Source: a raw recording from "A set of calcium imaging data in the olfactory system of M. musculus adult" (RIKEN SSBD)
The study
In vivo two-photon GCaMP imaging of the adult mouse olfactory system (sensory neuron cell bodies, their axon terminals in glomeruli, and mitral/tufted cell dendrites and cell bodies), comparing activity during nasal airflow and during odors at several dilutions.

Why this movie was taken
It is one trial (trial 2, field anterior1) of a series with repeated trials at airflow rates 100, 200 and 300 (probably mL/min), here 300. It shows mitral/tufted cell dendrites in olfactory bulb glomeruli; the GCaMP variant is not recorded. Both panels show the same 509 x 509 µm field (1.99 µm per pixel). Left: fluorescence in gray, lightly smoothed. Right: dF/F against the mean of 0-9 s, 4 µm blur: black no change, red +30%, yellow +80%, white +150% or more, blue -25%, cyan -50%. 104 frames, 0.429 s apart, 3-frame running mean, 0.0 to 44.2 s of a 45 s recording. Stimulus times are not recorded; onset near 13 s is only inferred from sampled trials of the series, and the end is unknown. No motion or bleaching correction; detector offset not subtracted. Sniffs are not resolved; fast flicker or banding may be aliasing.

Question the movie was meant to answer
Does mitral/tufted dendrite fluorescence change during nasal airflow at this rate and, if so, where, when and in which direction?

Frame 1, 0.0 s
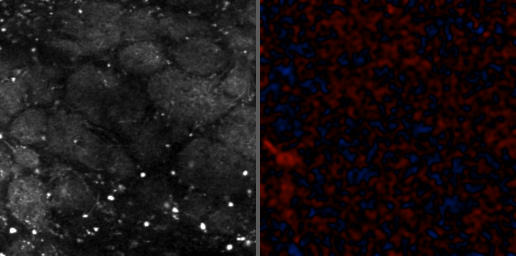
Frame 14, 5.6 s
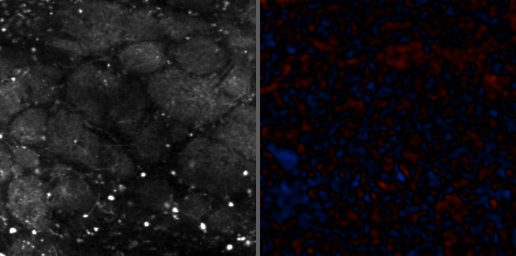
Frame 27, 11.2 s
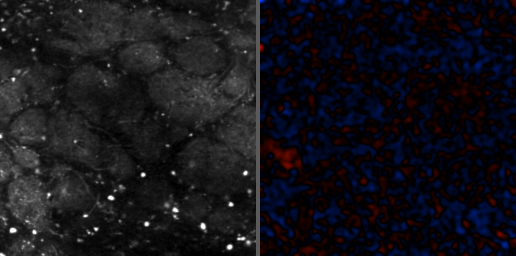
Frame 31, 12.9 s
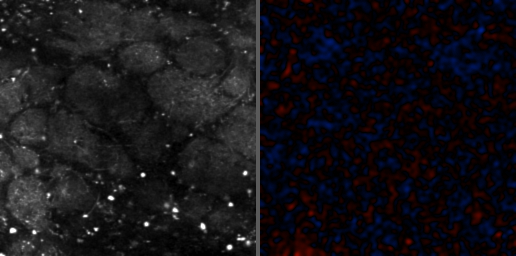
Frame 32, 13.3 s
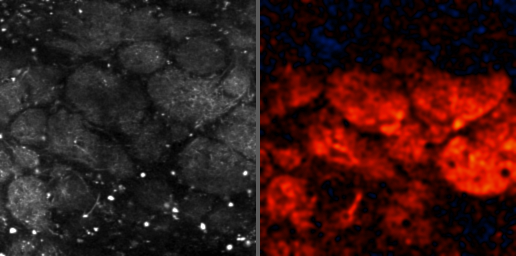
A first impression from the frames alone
The glomeruli that fluctuate most at rest seem to be those later suppressed, spared or recruited at offset. Seen: before onset, weak fluctuations filling whole glomeruli recur in a few places. The neuropil below the upper tuft is low at 4.7 s, up at 6.0 s, low at 8.6 to 9.9 s. The weak upper responder is up at 2.1 s and low at 8.6 to 9.9 s. The corner glomerulus is low at 0.9 and 11.2 s and mildly up at 3.4 s. The upper rounded one is low at 0.9 to 2.1 s and patchily up at 7.3 s. The same glomeruli later go negative, stay near baseline or rise late, while large strong responders such as the central tuft look quiet at rest. Established: calcium imaging can show a decrease only where there is tonic calcium to lose. Inference: two functional classes, one tonically active (perhaps by ambient odour or intrinsic bursting) and one silent but flow-driven. The notes treated each fluctuation separately and did not make this link.

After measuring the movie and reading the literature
Restless glomeruli tend to respond less to airflow
In one patch of mouse olfactory bulb, the glomeruli whose calcium wavers most before the air is switched on tend to brighten less when air arrives, but they are not reliably the ones that dip, and the most restless of all responds strongly.

The reader's strongest form of the claim fails first. Of 21 hand-drawn glomeruli, 9 are restless before onset (noise-corrected SD above 2%). Sustained suppression occurs in 1 of these 9 and in 1 of the 12 quiet ones; a weak sustained response occurs in 4 of 9 and 2 of 12, which is not significant. The most restless structure, the lower left tuft, sustains +143%. At 300 the below-tuft neuropil and the weak upper responder are first excited (+61% and +90%), and the corner glomerulus turns positive at 100.

A narrower statement holds in this field: restless glomeruli have smaller first responses to airflow. With resting SD and response from different trials, rho is -0.68 (bootstrap -0.87 to -0.38), negative in 6 of 6 movies. The sustained response is weaker (rho -0.46, interval reaching zero). Blind tiles agree (-0.36 and -0.37). Late recruitment is ambiguous: all four glomeruli above +20% after offset are restless and none of 12 quiet ones is, with a cutoff chosen afterwards, while the rank correlation is not significant.

The fluctuations themselves are real. Most sightings match in time and sign, drift is at most 0.1 pixel, and the ranking repeats across trials and at 36-44 s. Running mean and median subtraction do not produce the relation. dF/F scaling is a more serious concern: correcting for baseline keeps it, but plain absolute changes show none.

Cause is untested. Patches within a restless glomerulus move together, and different glomeruli are nearly independent. That favours spontaneous activity shared within a glomerulus over a field-wide whiff of odour or aliased breathing; this is inference. Quiet strong responders might still hold unsynchronised activity: their local SD exceeds their between-patch SD, though smoothing could do this. Tonic calcium was not measured, so the argument that only tonically active glomeruli can dip is established elsewhere, not shown here; depth of suppression follows resting SD in the one 100 trial but not at 300.

The nearest paper, PMC13116878, already reports a stable glomerulus-specific basal activity map and says it permits graded decreases. What may be new is the inverse relation to the airflow response. The source paper could not be read. All counts come from one field, probably one mouse, with ROIs drawn after the maps were seen; a second field and mouse are needed.

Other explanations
1. Shot noise, motion, bleaching: rejected as the source of the restless glomeruli (split-half covariance, drift at most 0.1 px, detrending); under 3%. 
2. dF/F normalisation: higher tonic calcium or background in F0 lowers dF/F. F0 partialled out -0.69 with area; dark offset subtracted -0.64; absolute dF with F0 partialled out -0.52/-0.42, but plain absolute dF -0.02. Unresolved without a calibrated indicator; about 20%. Out-of-focus light would lower both measures together, the wrong sign. 
3. Quiet strong responders are active but unsynchronised: tested in a check. Local patch SD still predicts early response (rho -0.61), but in quiet glomeruli local SD (1.5-2.5%) exceeds between-patch SD (0.6-1.4%). This may be local activity or noise shared by smoothed neighbouring pixels, so it is not excluded; about 20%. 
4. Aliased breathing or ambient odour common to the field: would co-modulate glomeruli; correlations are near zero. About 10%. 
5. Chance layout of one field, ROIs drawn after seeing the maps: torus-shift p<0.001, but n=21 glomeruli; about 25%.

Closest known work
Nearest: PMC13116878 (opened), a stable glomerulus-specific basal calcium map in awake mice, with fluctuations in high-basal glomeruli, sustained by sensory firing, airflow and cholinergic input; its discussion says the map permits graded decreases. Same: glomerulus-specific, stable resting activity and the tonic-calcium logic. Differs: Twitch-2B in mixed neurons, mostly awake, and in the passages read no correlation of resting fluctuation with airflow response. Left as new: only that inverse correlation, in one field. 
PMC6175855 (opened): inhibition is hard to detect by calcium imaging except where spontaneous activity raises calcium. Same principle; no correlation. 
PMC8059884 (opened): spontaneous glutamate and mitral/tufted calcium transients; suppression accompanies reduced glutamate. Odours; no resting variance. 
PMC3027679 (opened): with nasal airflow off, 75% of rat air-sensitive cells silent, 25% non-synchronised. Single units; no link to response sign in the passages read. 
PMC11908152 (opened): excited and suppressed mitral/tufted glomeruli, awake; no resting variance in the passages read. 
PMC3432043, PMC7230403 (opened): spontaneous unit activity; no such correlation in the passages read.
PMC10957668 (opened): the find terms gave no match.

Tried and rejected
Two discrete classes: rejected. Sustained suppression as the restless glomeruli's fate: 1 of 9 against 1 of 12. Weak sustained response (<30%): 4 of 9 against 2 of 12, p=0.33, though the same group differs in SD by rank (medians 2.8 vs 1.4%, p=0.04). Mixed weak-or-offset group: 6 of 9 against 2 of 12, p=0.03 and Mann-Whitney p=0.001, but the cutoffs were chosen after seeing the data and it includes the strongly driven lower left tuft. Offset by rank: not significant; late-rest SD gave rho 0.46, p=0.035 uncorrected. Shared odour or breathing: near-zero cross-correlation. Skewness as a burst sign: 0.73 in the lower left tuft, mixed elsewhere. 
Processing: the 3-frame mean applies to every glomerulus equally and every-third-frame analysis gives -0.72; skipping the median subtraction gives -0.69. The light smoothing of the gray panel can inflate local SD in dim regions. Choice of still frames did not matter: all 104 frames were used. 
Not testable here: other fields or mice, breathing, sensory input, calibrated tonic calcium.

